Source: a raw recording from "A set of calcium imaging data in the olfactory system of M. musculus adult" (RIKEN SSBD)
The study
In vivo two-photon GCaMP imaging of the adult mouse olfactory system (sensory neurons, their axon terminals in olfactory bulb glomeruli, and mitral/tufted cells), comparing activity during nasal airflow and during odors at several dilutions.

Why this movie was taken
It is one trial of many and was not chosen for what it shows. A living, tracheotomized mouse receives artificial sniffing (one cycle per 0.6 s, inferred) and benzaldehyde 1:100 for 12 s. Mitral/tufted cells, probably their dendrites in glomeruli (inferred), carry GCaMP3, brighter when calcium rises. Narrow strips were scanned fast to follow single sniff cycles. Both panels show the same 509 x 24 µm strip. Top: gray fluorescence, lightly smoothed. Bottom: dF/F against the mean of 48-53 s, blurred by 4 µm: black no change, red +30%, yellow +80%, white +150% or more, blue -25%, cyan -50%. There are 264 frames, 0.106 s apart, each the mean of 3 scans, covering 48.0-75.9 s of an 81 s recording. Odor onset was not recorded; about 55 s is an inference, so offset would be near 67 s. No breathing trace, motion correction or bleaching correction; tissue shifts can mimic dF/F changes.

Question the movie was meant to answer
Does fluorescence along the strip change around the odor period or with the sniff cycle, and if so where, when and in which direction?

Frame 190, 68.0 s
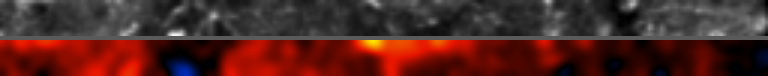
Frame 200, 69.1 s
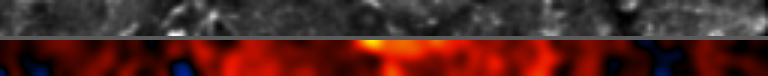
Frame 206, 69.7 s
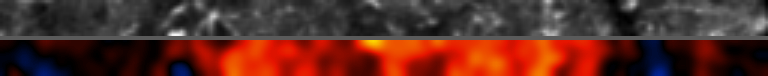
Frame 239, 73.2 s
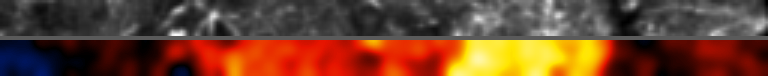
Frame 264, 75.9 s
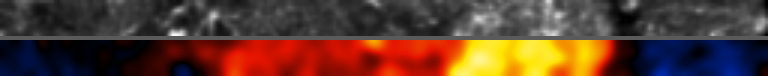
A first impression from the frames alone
The gap-bordering domain reactivates in sniff-paced steps after the odor, half a cycle out of phase with its odor response. Frames: after falling to about +7-10% by 68.3 s, this domain climbs over several sniffs to about +99% at 72.8 s and still averages about +85% at the end, within its old sharp borders, while both flanks are near or below baseline. The notes measure its peaks about 0.28 s later in the cycle than during odor, while the rhythm at the bright processes keeps its phase, and record the same behaviour in three other trials. Knowledge: GCaMP3 decays within about a second, so calcium entry must continue. Inference: a ramp with a new phase is unlike residual odor alone, which should decay. It could be an off-response, release from inhibition with drive arriving in exhalation, receptor recovery from saturation or depolarization block as odor falls, or odor desorbing from mucus and reaching receptors in the other airflow direction.

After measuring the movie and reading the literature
Smell response returns after odor, out of step
In one patch of a mouse's olfactory bulb the response to a concentrated odor faded, almost vanished about a second after the odor apparently ended, then grew back over several seconds, peaking nearly half a sniff cycle later than before, in all four repeats examined; the cause is untested.

First, what could not be tested: there is no airflow, gas or stimulus record, no blank, no dilution series, no sensory-terminal image and probably one mouse. The source paper could not be read. The cause is therefore open.

What is seen. During apparent odor the domain beside the dark gap is the brightest, its signal cresting once per sniff. It fades most of five regions in 4 of 4 trials and by 68.3 s is nearly dark (dF/F 0.07-0.11 across trials). It then climbs over about seven sniffs to 0.77-1.02 and holds to the end of the film, while the mean of both outer flanks stays at baseline. The first reader's observation stands, although 'steps' is better called a graded ramp with a sniff-rate ripple.

The timing change is also real. Against a clock from bright processes whose phase stays fixed, 64 of 64 odor cycles crest early and 44 of 44 later cycles crest late, a shift of 0.40-0.48 cycle. It survives brightness matching, 0.96-0.98 against 0.37-0.40 cycle in 4 of 4, so a general link between weak response and late peak is not enough. Indicator decay, tissue shift, clipping, detrending and scan averaging do not explain it.

Measurements that narrow the claim. The mid-left domain also dips and partly returns in 4 of 4 trials, without a consistent ripple. The intermediate zone and, very weakly, the right flank carry the late ripple, perhaps as scattered light. The return shrinks from trial 6 to trial 9 while the odor response does not, which simple build-up of leftover odor would not predict. A waveform test between tonic drive with dips and separate bursts was undecided.

What it may mean. My best guess, at 45%, is that inputs to this domain adapt or block under strong benzaldehyde, recover as it thins, and are then driven by a trace in the nose that each clean inhalation dilutes, so the signal dips where it used to crest. An artificial-inhalation study proposes such washout for odorants arising in the nose, and peripheral adaptation is supported in glomeruli. Central release from inhibition (25%) or an odor leak (15%) remain.

Nearest opened paper is PMC6597857. What is left as new is a domain that nearly falls silent and then returns for seconds in near-antiphase to its own odor response. I found no printed account, but searches ran out and several relevant papers, including the source, were unavailable. Terminal imaging with gas and airflow sensors would decide.

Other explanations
1. Central off-response: release from inhibition, with sniff-locked inhibition cutting into tonic excitation. About 25%. For: ripple minimum falls where the left flank's ripple crests; the return appears where the response was strongest; off-responses exist in glomerular regions (2%, PMC3578271). Against: starts about 1 s after offset and climbs for 4-5 s. Nothing here separates input from circuit.
2. Weaker drive simply peaks later. About 8%. For: phase lags as the response fades (0.90 to 0.95, more at offset) and advances as the return grows (0.44 to 0.37). Against: at matched brightness phase still differs by about 0.4 cycle in 4 of 4.
3. A second or leaking odor pulse from the olfactometer. About 15%. For: no gas record; it would repeat in every trial. Against: outer flanks stay at baseline, so it would have to be weak, and the late phase needs another reason.
4. Motion, focus, bleaching, averaging or display. Under 3%. Against: stable flanks, same borders, dark interval at similar registration, both panels agree. Scattered light from D may explain the weak late ripple in neighbors, not D itself.
5. Slow indicator decay. Under 2%: the signal falls to 0.07-0.11 before rising.
The remainder is for mixtures and unknowns.

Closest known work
Nearest: PMC6597857 (opened), mitral/tufted imaging with artificial inhalation. Same: proposes in-nose odorants driving inputs and removed by each clean inhalation; small post-odor transients from incomplete clearance; suppression by clean-air inhalation. Differs: 0.25 Hz; in the passages read, no delayed large return and no phase change between odor and aftermath. What is left as new: one domain nearly falls silent, then returns for seconds in near-antiphase to its own odor response.
PMC3578271 (opened): transient off-responses in 3% of responding juxtaglomerular cells and 2% of glomerular regions; rebound in inhibited cells. Differs: not a delayed return in a strongly excited domain; no sniff phase in passages read.
PMC6397952 (opened): mitral/tufted cells responding to concentration decrements. Differs: spikes, twofold steps.
PMC4585128 (opened): peripheral habituation; cites Lecoq 2009. Differs: no delayed return in passages read.
PMC5951802 (opened): responses decline until offset. Differs: no rebound in passages read.
PMC8059884 (opened): glutamate signals returning slowly after offset. Differs: no dip and return in passages read.
PMC11908152 (opened) and PMC13116878 (opened): concentration curves, and basal activity; background only.
Recalled, not available: Patterson 2013 odor afterimage, Ghatpande and Reisert 2011, Lecoq 2009. PMC5960692: search abstract only, fly post-stimulus responses.

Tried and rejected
Motion/focus: registration of two static regions gives about 1 enlarged px (1/3 true px) shifts for the bright processes, 1.2-1.8 when D is dark and 0.7-1.0 during the return, so not its cause; sideways drift up to 0.23 px vertically on the right in trial 6 is small. Motion ripple scaled by brightness: baseline ripple in D is only 0.02-0.04 and at another phase. Frame repeats, clipping: none that matter. Decay correction at 0.4, 0.5 and 0.7 s leaves the shift. Moving-average detrending: replaced by single-cycle fits, same result. Averaging of three scans limits timing to about 0.1 s per frame; it cannot create a 0.25 s shift relative to a clock in the same frames. Blurring and scatter could carry weak ripple into neighbors. Waveform skew, to tell tonic-plus-dip from pulses, is near zero: not decisive. Whether the phase jumps or slides at 67-68.5 s: ripple too weak to tell. My earlier statement that D alone climbs was too broad: the mid-left region returns too.

